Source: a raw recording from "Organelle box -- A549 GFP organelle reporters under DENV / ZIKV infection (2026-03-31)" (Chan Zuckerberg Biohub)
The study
Live A549 human lung adenocarcinoma cells, each well carrying one GFP-tagged organelle marker, were imaged in 3D every 6 h on a spinning-disk confocal in two uninfected wells, one Dengue-infected well and one Zika-infected well. The collection allows organelles to be compared across these conditions.

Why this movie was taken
It is one uninfected control field (well A1) among 18 uninfected, 9 Dengue and 9 Zika fields with this marker. No virus was added; no other treatment is stated. Left: GFP-tagged SEC61B, marking endoplasmic reticulum, as a maximum projection that may not span the cells' whole depth. Right: label-free phase reconstructed from brightfield, one plane. Machine-predicted nucleus and membrane channels are not shown. There are only 4 frames, at 0, 6, 12 and 18 h after the first; cells can move, divide or detach unseen between them. Scale 0.352 µm per pixel. GFP is reduced in size and shown with gamma 0.7 and fixed contrast; the brightest parts can saturate. Bleaching, drift and focus are uncorrected. Fields of one well may overlap and are not independent replicates.

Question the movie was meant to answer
Without virus, how do the cells and their SEC61B signal look over 18 h, and what, if anything, changes?

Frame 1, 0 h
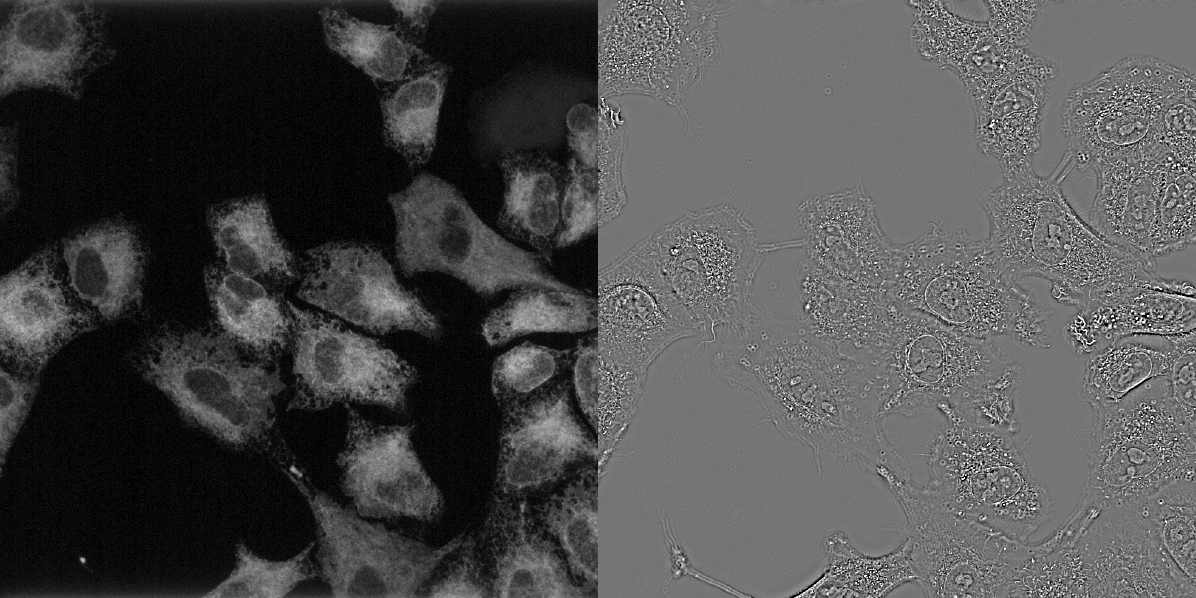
These A549 lung adenocarcinoma cells carry GFP on SEC61B, a small tail-anchored subunit of the Sec61 translocon, through which new secretory and membrane proteins enter the ER. The tag therefore outlines ER membrane, including the nuclear envelope that is continuous with it. In other work, dengue and Zika viruses rebuild this membrane into replication compartments. This uninfected field shows how much the ER and the cells vary without virus.

At the start the cells look healthy and adherent, spread in loose islands with open substrate between them. Most organise their ER conventionally: a rim encircles a dark nucleus, a dense mass lies to one side of it, and the network opens into a lacy mesh toward the edge. The dense mass probably combines stacked sheets with greater cell thickness, since a projection sums neither evenly. Phase shows nucleoli, cytoplasmic granules and thin lamellae reaching beyond the bright ER, plus slender processes bridging some neighbours.

Reporter level differs among cells. A large, well-spread cell at the upper right of the island gives almost no GFP, while an elongated neighbour has smooth, diffuse signal with little resolved mesh, perhaps from tightly packed ER or focus. No cell is clearly in mitosis or dying.

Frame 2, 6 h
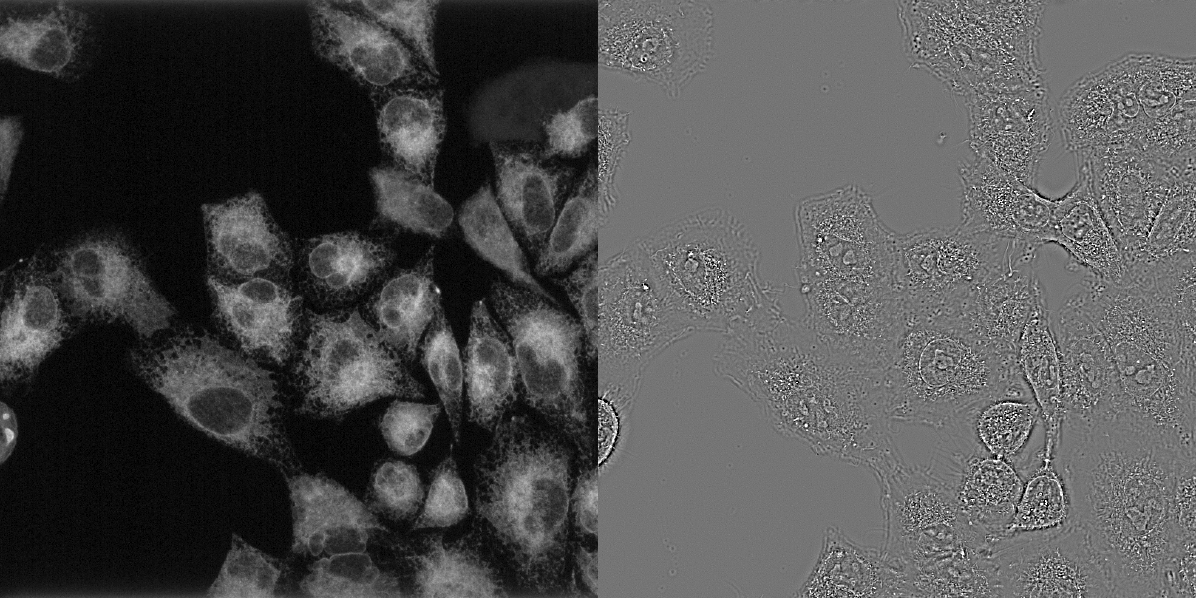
The uninfected cells are probably proliferating and rearranging, with their ER architecture largely preserved. Cells or parts of cells in view rise from roughly 28 to 35, while the area they cover grows only from about 64% to 67%, so the change is mainly crowding. The gap beside the central island has partly filled with smaller cells, including three compact, refractile ones where a single spread cell lay. Nuclear outlines in SEC61B or phase argue against mid-mitosis. Phase shows two slender links, one joining two of the compact cells and one joining the third to a spindle-shaped neighbour. They may be late division bridges between two pairs of respreading sisters, although retraction fibres or migration could also explain them.

The elongated cell with diffuse SEC61B has been replaced by two smaller cells with the same smooth, dimmer signal. Phase shows them still meeting at a narrow neck, so they are probably its daughters. If so, that pattern passes through division, making focus a less likely cause than I suggested. Elsewhere the lacy mesh and dense juxtanuclear ER persist, and several nuclei look lobed, so such shapes occur without virus.

A rounded cell cut off by the field edge holds two bright SEC61B inclusions. Its smooth outline and fine retraction fibres fit mitotic rounding at least as well as stress or early death.

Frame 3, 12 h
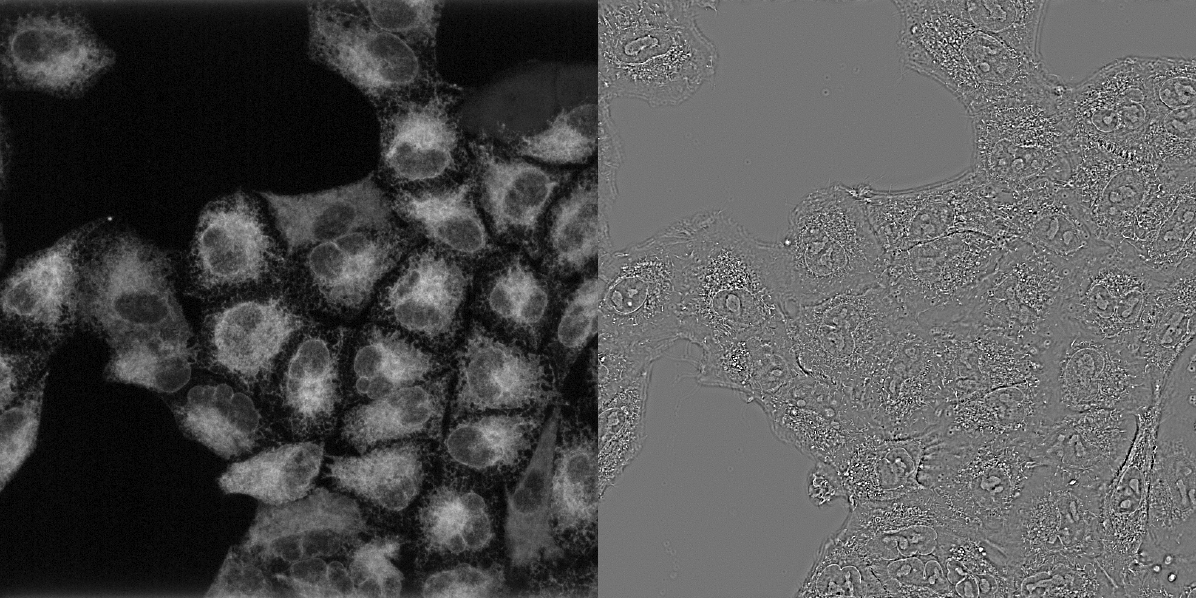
The uninfected cells are closing into an epithelial-like sheet, probably through division, respreading and migration together; they now cover about 73% of the field. The compact, refractile cells are gone and polygonal cells fill their place, which fits respreading daughters, although six-hour gaps prevent tracing them. The large cell with an oval nucleus beside the open substrate has been replaced by smaller ones. Phase shows continuous cytoplasm across the dark lanes in SEC61B, so these are mostly thin, ER-poor cell margins, not open substrate.

Crowding has not visibly squeezed the ER. Its projected area per whole cell is about 700 square micrometres, within the spread of the earlier frames, and nuclear rims, peripheral mesh and dense juxtanuclear ER remain. That dense ER often sits in a nuclear indentation, perhaps near the centrosome. Several nuclei are multilobed, some with small round satellites that could be micronuclei; this shape variation occurs without virus.

Smooth SEC61B persists in a broad cell at the island margin and in a narrow cell wedged lower in the sheet, beside sharply resolved neighbours. If these are the earlier smooth pair, they have moved tens of micrometres, but their lineage is uncertain. A thin seam now divides the nearly GFP-negative territory, so it holds two such cells, either daughters or neighbours.

A spread cell with a nuclear rim occupies the field edge where the rounded cell lay, as expected if that cell finished mitosis and respread, though it could be a different cell.

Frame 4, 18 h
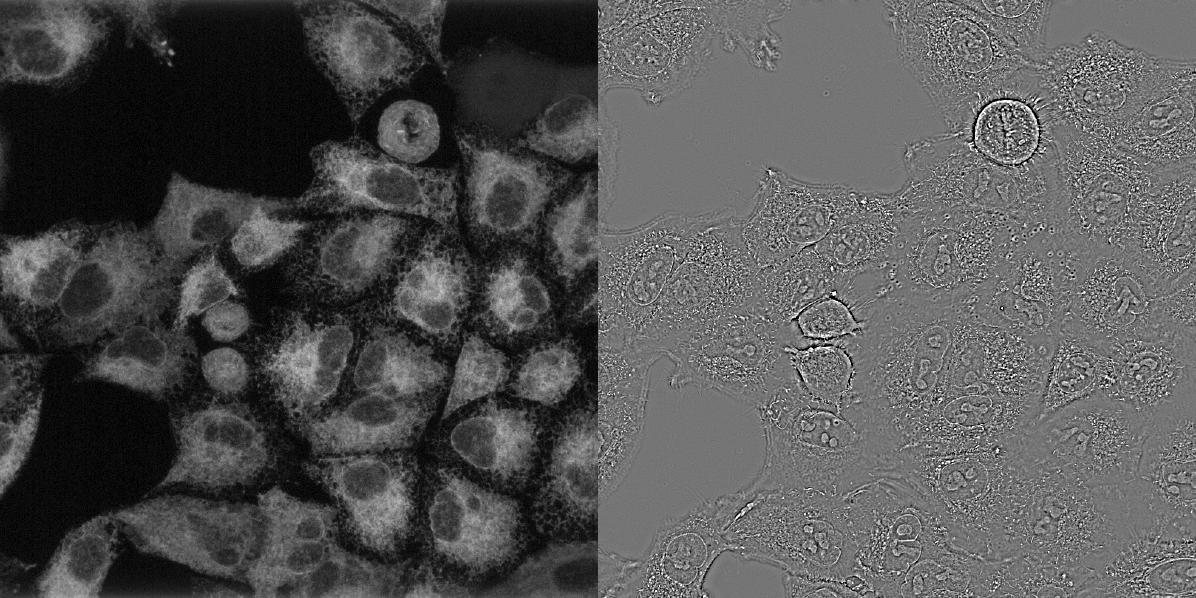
The uninfected culture is still dividing, and this frame catches mitosis directly. Near the upper neck of the island, a cell has rounded up to about 22 micrometres across on radiating retraction fibres. Phase shows a central bar, probably a metaphase plate, and SEC61B forms a thick peripheral shell around an irregular dark centre with no nuclear rim. This fits the known exclusion of ER from the metaphase spindle zone (PMC13337110), once the nuclear envelope breaks down.

Lower in the island, two round cells of equal size, about 16 micrometres each, face each other across a clear gap. That is close to the size expected if a cell like the metaphase one split in half. Neither has a distinct nuclear rim, SEC61B has no broad dark centre in either, and one keeps a small dark slit across the axis joining them. They are probably sisters at the end of mitosis, just after cytokinesis. Compact angular pairs nearby could be older daughters respreading.

Meanwhile the sheet keeps advancing over open substrate. Cell cover rises from about 73% to 82%, the largest gain so far, while the number of cells in view increases little. Spreading or inward migration therefore contributes alongside division.

Interphase cells keep their rims, dense juxtanuclear ER and lacy mesh, while smooth-textured and nearly GFP-negative cells persist. Projected ER area varies widely from cell to cell, with no clear shift since the start. The ER changes most with the cell cycle here.

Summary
SEC61B sits in the membrane of the ER, where new secretory and membrane proteins enter, so its GFP tag follows how each cell distributes that organelle. At 0 h, the A549 cells lay in loose islands, with ER running from the nuclear envelope through a dense juxtanuclear mass to a lacy periphery. By 6 h, smaller cells had partly filled gaps, and compact, refractile cells linked by slender strands were probably respreading sisters. At 12 h, polygonal cells occupied that area and formed a more continuous sheet, with thin, ER-poor margins between neighbours. At 18 h, one rounded cell was in mitosis, probably metaphase, with its ER in a peripheral shell and no nuclear rim. Two smaller, facing round cells were probably sisters just after cytokinesis. Interphase cells kept the same ER plan throughout. Division probably drove much of the filling, but spreading and migration, including entry from outside the field, also could have contributed; six-hour gaps prevent lineage tracing.

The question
The movie answers partly. Without virus, the cells remained mostly adherent and closed over open substrate: cover rose from about 64% to 67%, 73% and 82% of the field, and cells in view from roughly 28 to about 40. Two other uninfected fields filled similarly. Nuclear rims, juxtanuclear ER and peripheral mesh recur in all four frames, with no field-wide collapse or lasting redistribution. Projected ER area per cell varied widely, without a clear trend. The clearest reorganisation was mitotic, at 18 h. One rounded cell with bright inclusions at the field edge at 6 h could have been mitotic or stressed; a spread cell lay there at 12 h. No interphase cell here gained the compact, very bright juxtanuclear SEC61B masses that appear in one Dengue and one Zika field of the same experiment, and which in other work mark flavivirus replication compartments (PMC10754076). Typical SEC61B brightness hardly changed, but uncorrected bleaching and focus prevent conclusions about its abundance. One field cannot represent all controls or measure an infection effect.

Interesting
1. Smooth, dimmer SEC61B recurs beside brighter, meshed neighbours, including two probable daughters at 6 h, while a nearly GFP-negative territory persists throughout and is visibly two cells by 12 h. The smooth pattern may reflect sheet-rich ER or a heritable expression state; the dim cells may have silenced or lost the reporter, and similar cells occur in another uninfected field. Confidence is moderate for persistent variation, low for inheritance. Track lineages every 10 min, stain endogenous ER proteins and use electron microscopy.

2. Lobed nuclei and small satellites, clearest at 12 and 18 h, could reflect chromosome missegregation or simply folded envelopes. Confidence is high for lobing, low for micronuclei. Image DNA and lamin in 3D, following cells through division.

3. Dense ER often occupies a nuclear indentation. Centrosomal microtubules could organise it, since ER sheets gather near the interphase centrosome in other cells (PMC13337110). Vimentin is an alternative, because it can accumulate at nuclear concavities in breast cancer cells and is needed for TGFβ-induced nuclear distortion in A549 (PMC11647624). Confidence is moderate for the association, low for mechanism, because cell thickness adds to a projection. Label centrosomes, Golgi, vimentin and a cytosolic volume marker, then compare nocodazole with vimentin loss.

